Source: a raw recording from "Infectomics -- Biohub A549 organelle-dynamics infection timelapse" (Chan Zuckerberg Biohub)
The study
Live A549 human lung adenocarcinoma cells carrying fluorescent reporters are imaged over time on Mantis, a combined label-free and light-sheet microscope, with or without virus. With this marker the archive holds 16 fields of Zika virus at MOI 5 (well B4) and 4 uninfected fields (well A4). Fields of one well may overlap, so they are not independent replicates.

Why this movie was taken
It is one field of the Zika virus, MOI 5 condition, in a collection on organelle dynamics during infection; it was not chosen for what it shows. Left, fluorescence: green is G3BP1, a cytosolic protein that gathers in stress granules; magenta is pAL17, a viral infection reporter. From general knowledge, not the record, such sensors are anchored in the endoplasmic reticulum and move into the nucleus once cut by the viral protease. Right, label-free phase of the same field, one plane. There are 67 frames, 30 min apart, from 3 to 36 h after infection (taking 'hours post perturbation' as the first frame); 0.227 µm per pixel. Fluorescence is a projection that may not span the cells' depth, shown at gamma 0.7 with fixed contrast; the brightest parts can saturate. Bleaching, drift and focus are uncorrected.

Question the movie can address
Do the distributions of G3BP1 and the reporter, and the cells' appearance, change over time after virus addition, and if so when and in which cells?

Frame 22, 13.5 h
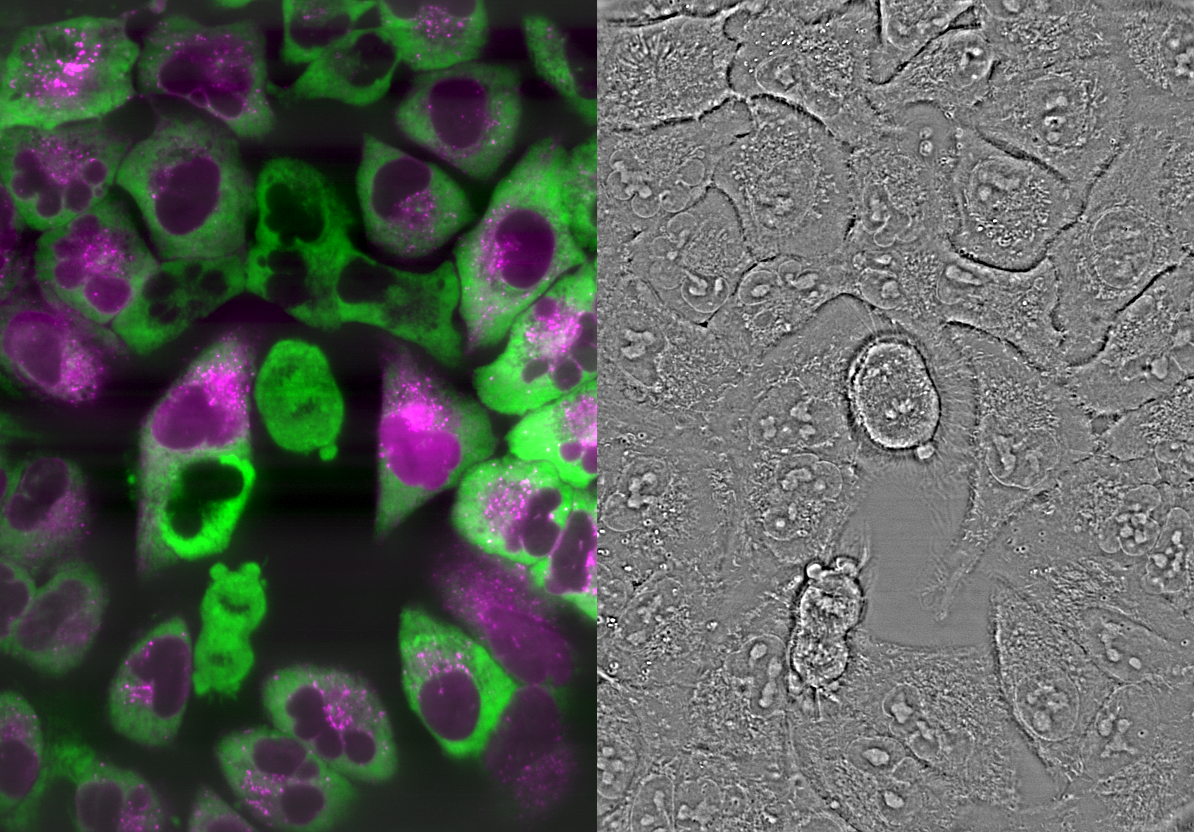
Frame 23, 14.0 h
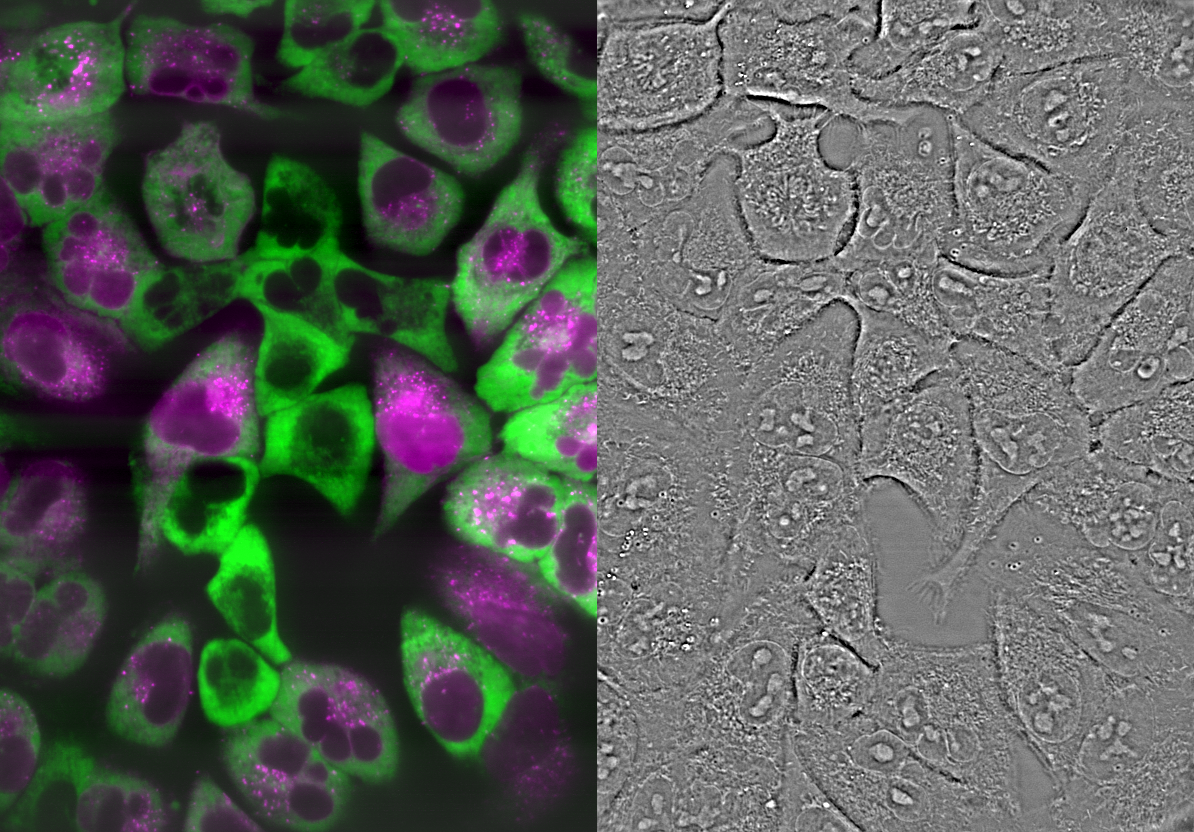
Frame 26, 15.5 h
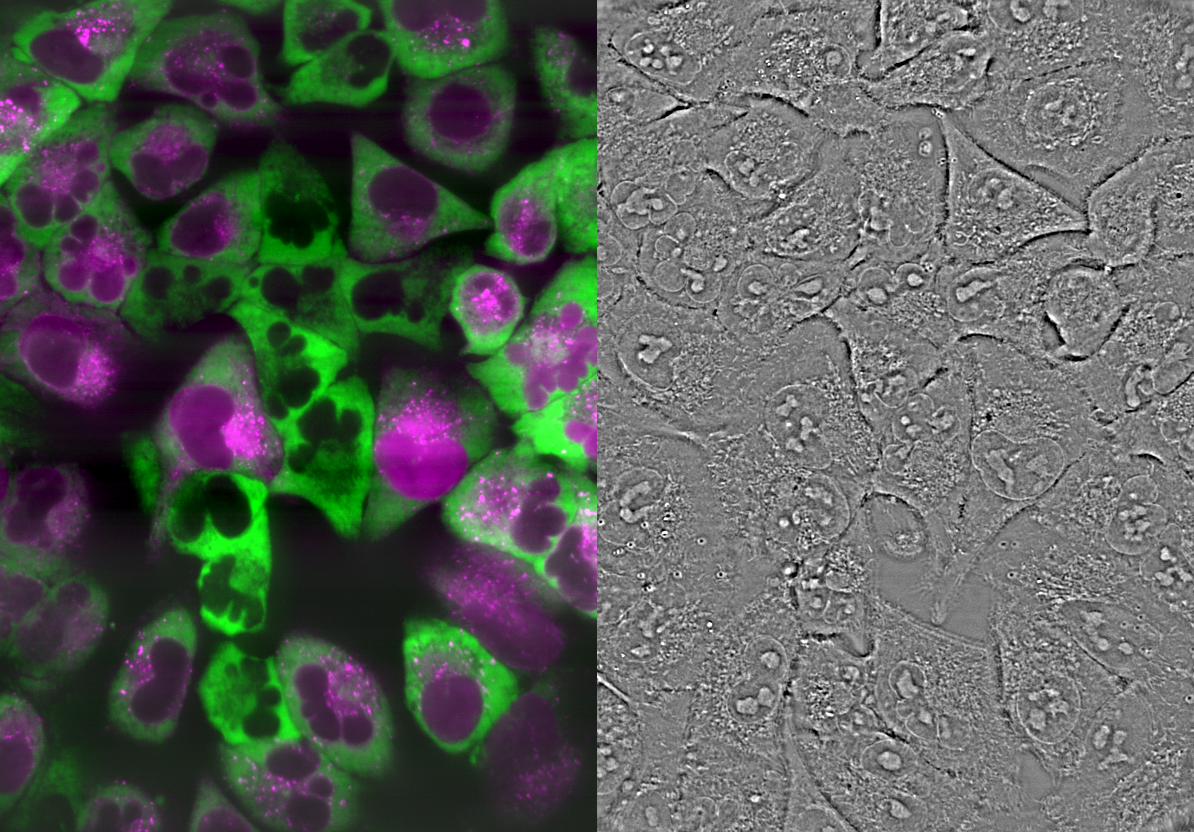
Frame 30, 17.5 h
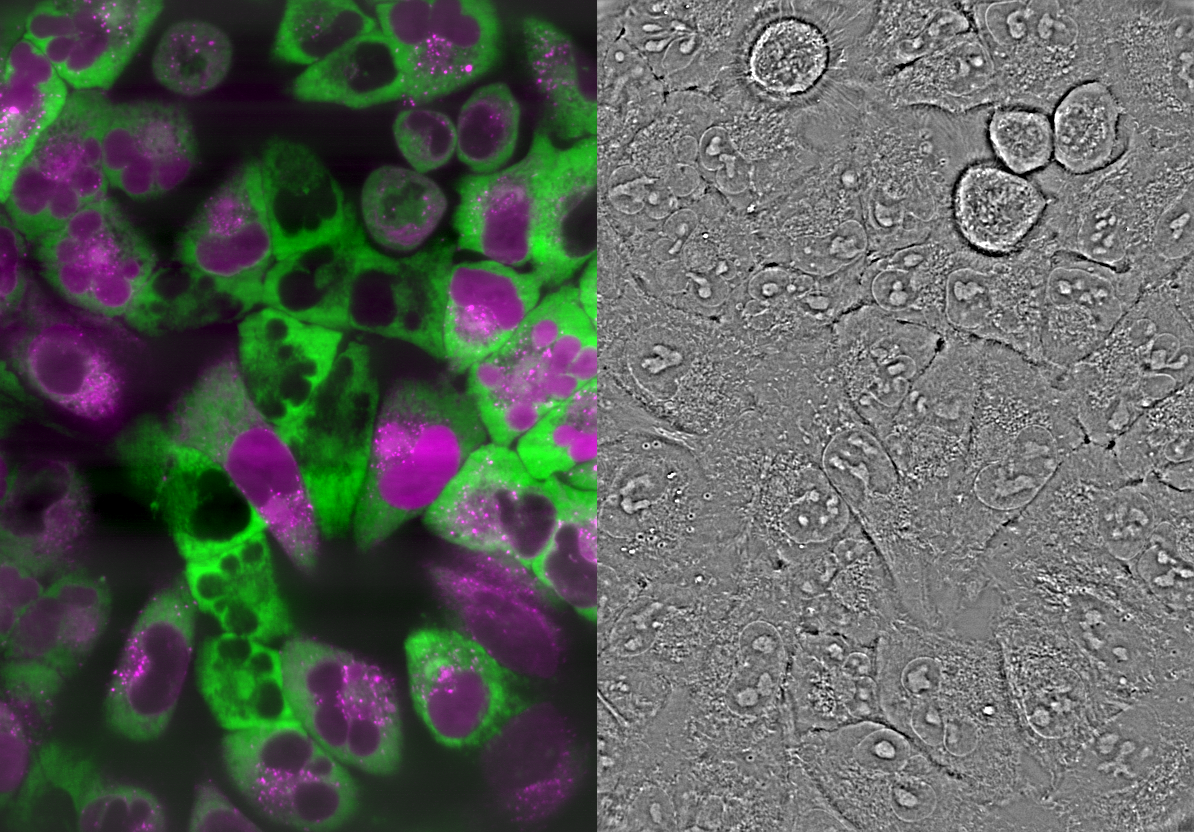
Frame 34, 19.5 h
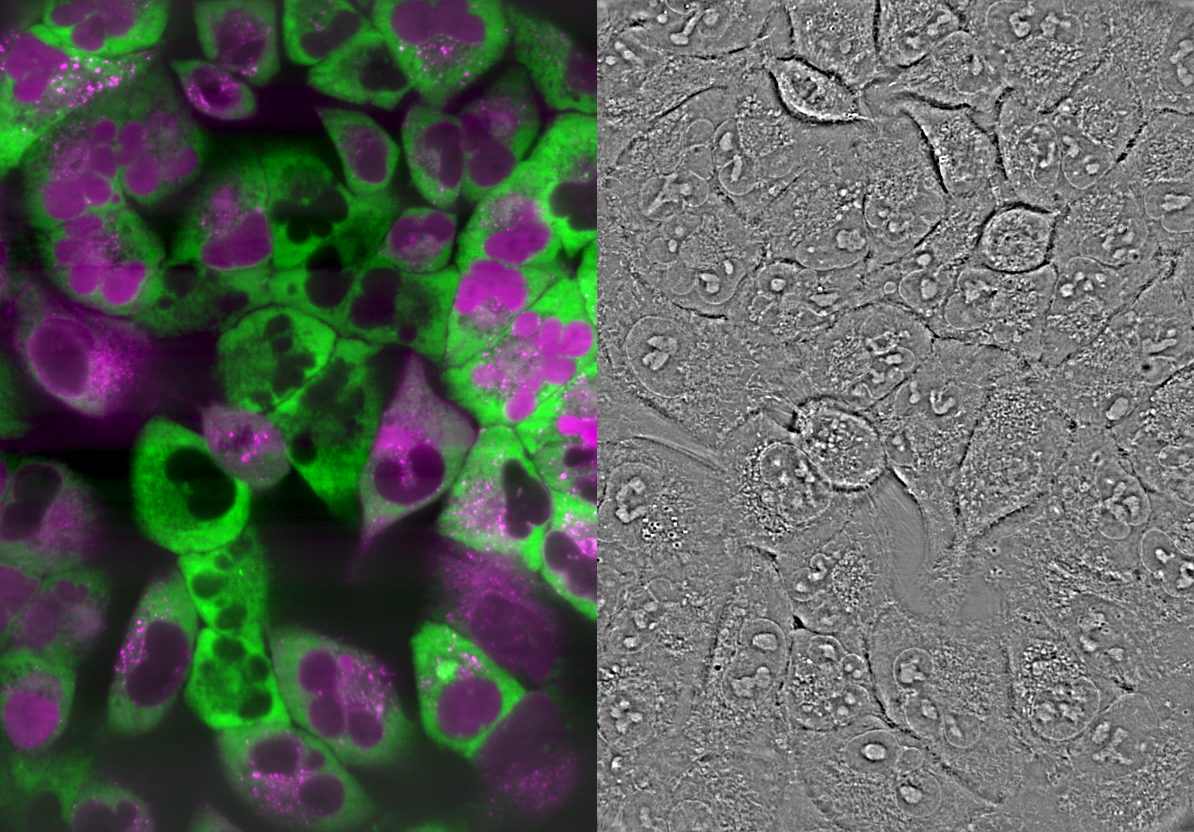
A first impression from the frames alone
The first G3BP1 condensation appears together in two sister cells, then their fates diverge. The notes call these 'two adjoining cells'. Followed back through the sheets, they appear to be the pair born at 13.5-14 h. Both stay diffuse for about 6 h and then form foci within the same hour (20-20.5 h). The equally G3BP1-rich pair born just above them at the same time stays smooth. High G3BP1 expression alone therefore does not set the onset. Inference: an inherited state, such as shared viral RNA load, PKR level or a mitotic error, sets the stress-granule clock. The sisters then differ: one keeps small dots while the other condenses into a dense mass and shrinks, so later events matter too.

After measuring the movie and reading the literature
Some sister cells form G3BP1 dots together
In Zika-exposed cultures, two cells born from one division formed bright dots of the stress protein G3BP1 about an hour apart; 6 of 11 scored sister pairs matched this closely and 5 did not, and the later difference between the first two cells was temporary.

Not done: a blinded count of all divisions, a comparison with expression-matched non-sisters, and any staining. The claim below is therefore limited to 11 pairs scored by eye.

Two G3BP1-rich cells in a Zika-exposed field are true sisters: the mother is rounded at 13.0 h, in anaphase at 13.5 h and split at 14.0 h. Both stay smooth for about five hours. The upper cell shows its first distinct focus at 19.0 h and many at 20.0 h; the lower goes from none to six at 20.0 h. The gap is at most two 30-min frames.

Two other parts of the claim weaken. The pair above, born at the same time, stays smooth by eye, but it measured dimmer just before onset, so it is not a matched control. The sisters' fates do not lastingly diverge: the lower cell shows a diffuse perinuclear mass and shrinks at about 22-26 h, then carries small foci again from 26.5 h, and later both sisters look alike.

Does sisterhood matter? Among pairs in which at least one daughter formed foci, 6 of 11 began within an hour and 5 did not. Random re-pairing gives 0.9 matches across fields and 2.0 within fields. But the tolerance was chosen afterwards: at one frame, 4 of 11 match and the target pair does not. In the most telling single case, in field 003002, two bright touching cells divided within about an hour of each other; one pair of daughters formed foci at 19.0 h, while a touching daughter of the other waited until about 25.5-26 h. Birth-to-foci time varied from about 1 to 10 h, arguing against division as the timer.

Strong foci rose in all four infected fields measured and not in four uninfected fields; at a looser threshold one uninfected field also rose. There is one well per condition, so well effects remain possible. The target pair carries almost no reporter: its infection is untested. A projection of limited depth, with cells changing shape, could shift onset times but is unlikely to make foci that persist for hours.

Seen: sisterhood, foci and timing. Inferred: an inherited state such as viral load or sensor level. Shared expression, shared location and a common wave of onsets remain open. The foci may be RNase L-dependent bodies, which wild-type A549 cells are reported to make in response to dsRNA (PMC10830107, the nearest paper opened). Similar sister fates are known elsewhere (PMC6299096, abstract). What is left as new is sister-matched timing of G3BP1 foci in infected cultures, not found in limited searches; the record has no paper.

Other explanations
1. Coincidence in a field-wide onset wave: 001002 strong spots go 12 to 61 between frames 25 and 31; a neighbouring reporter-positive pair starts about frames 36-37, 1-3 frames after the target. For the target pair alone this is not excluded (about 35%); less likely for all 11.
2. Shared expression level, reporter level or position without an inherited infection state: not excluded (about 35%). The target pair was brighter than its supposed control. Against: the one 003002 instance, and dim cells that form foci.
3. Time since division or mitotic error: disfavoured. Birth to joint onset is about 1-2 frames (a main reporter pair; 001002), 8 (003002), 10-12 (target), about 20 (003002). Lobed nuclei also occur in uninfected cells and in cells without foci.
4. Projection, focus or display artefact: the archive's projection may miss depth and overlay cells; a cell that rounds or moves into the imaged depth could seem to gain foci, and neighbours could do so together. This could shift onset by a frame or more, and the target changes shape at 35-36. It is unlikely (<10%) to create the foci, which persist for hours, are green only and are rare in uninfected fields. Bleed-through spots were excluded in the detector. Gamma and saturation affect brightness comparisons.
5. Identity: dots may be RNase L-dependent bodies rather than stress granules (PMC10830107: wild-type A549 makes only these in response to dsRNA). G3BP1 alone cannot tell.

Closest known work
Nearest opened: PMC10830107 (passages). ZIKV-infected A549; SGs in about 10% of infected cells at 24 h, nearly all p-eIF2alpha positive; wild-type A549 makes RNase L-dependent bodies rather than SGs in response to dsRNA. Same: cell line, virus, G3BP1 foci in only some cells. Different: passages read concern stained cells, no lineage. Left as new: onset timing compared between sisters.
PMC6613768 (opened, a check, only references returned; abstract): ZIKV disrupts arsenite-induced granules and redistributes SG proteins. No lineage in the abstract.
PMC7008361 (not opened; abstract): live imaging of RNase L-dependent bodies. No sister comparison in the abstract.
PMC6299096 (not opened; abstract): sister fates in a colon cancer line are similar and not explained by proximity. Same logic; not infection or condensates.
PMC9640912 (not opened; abstract): protease-cleaved live reporter of dengue infection in single cells; no G3BP1 or sisters.
Oscillating stress granules in hepatitis C virus infection are recalled from memory only; the search did not return that paper.

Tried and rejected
Difference-of-Gaussian counts were dominated by texture and edges: they rose in uninfected fields too (contrast >0.3: A_001000 170 to 390, A_000000 226 to 434). The curvature-ratio detector finds visible foci and separates wells only at its strict threshold (>0.2), frames 1 to 67: infected 20 to 170, 35 to 236, 25 to 152, 20 to 170; uninfected 27 to 29, 30 to 27, 33 to 17, 19 to 11. At >0.12 uninfected A_001000 still rose 79 to 141 and A_000000 90 to 113, and infected 001001 was already high early (66-75 at frames 7-13, >0.2) before falling to 19. Controls A_001000 and A_000001 are folders other6 and other9, found already decoded and identified from list order. The box over the upper control pair was contaminated by neighbours (8-44 spots) and unused; that pair was judged by eye. Checks returned no measurement.
Not scored: main pairs born at 29 and 31 and the 001001 pair born at 33-34 (overlap); a 003002 pair born about 35-37, in which one daughter later shows a ring-like mass and the other does not, possibly discordant; pairs with no foci in either daughter (concordant, but uninformative about timing; some followed only part way).

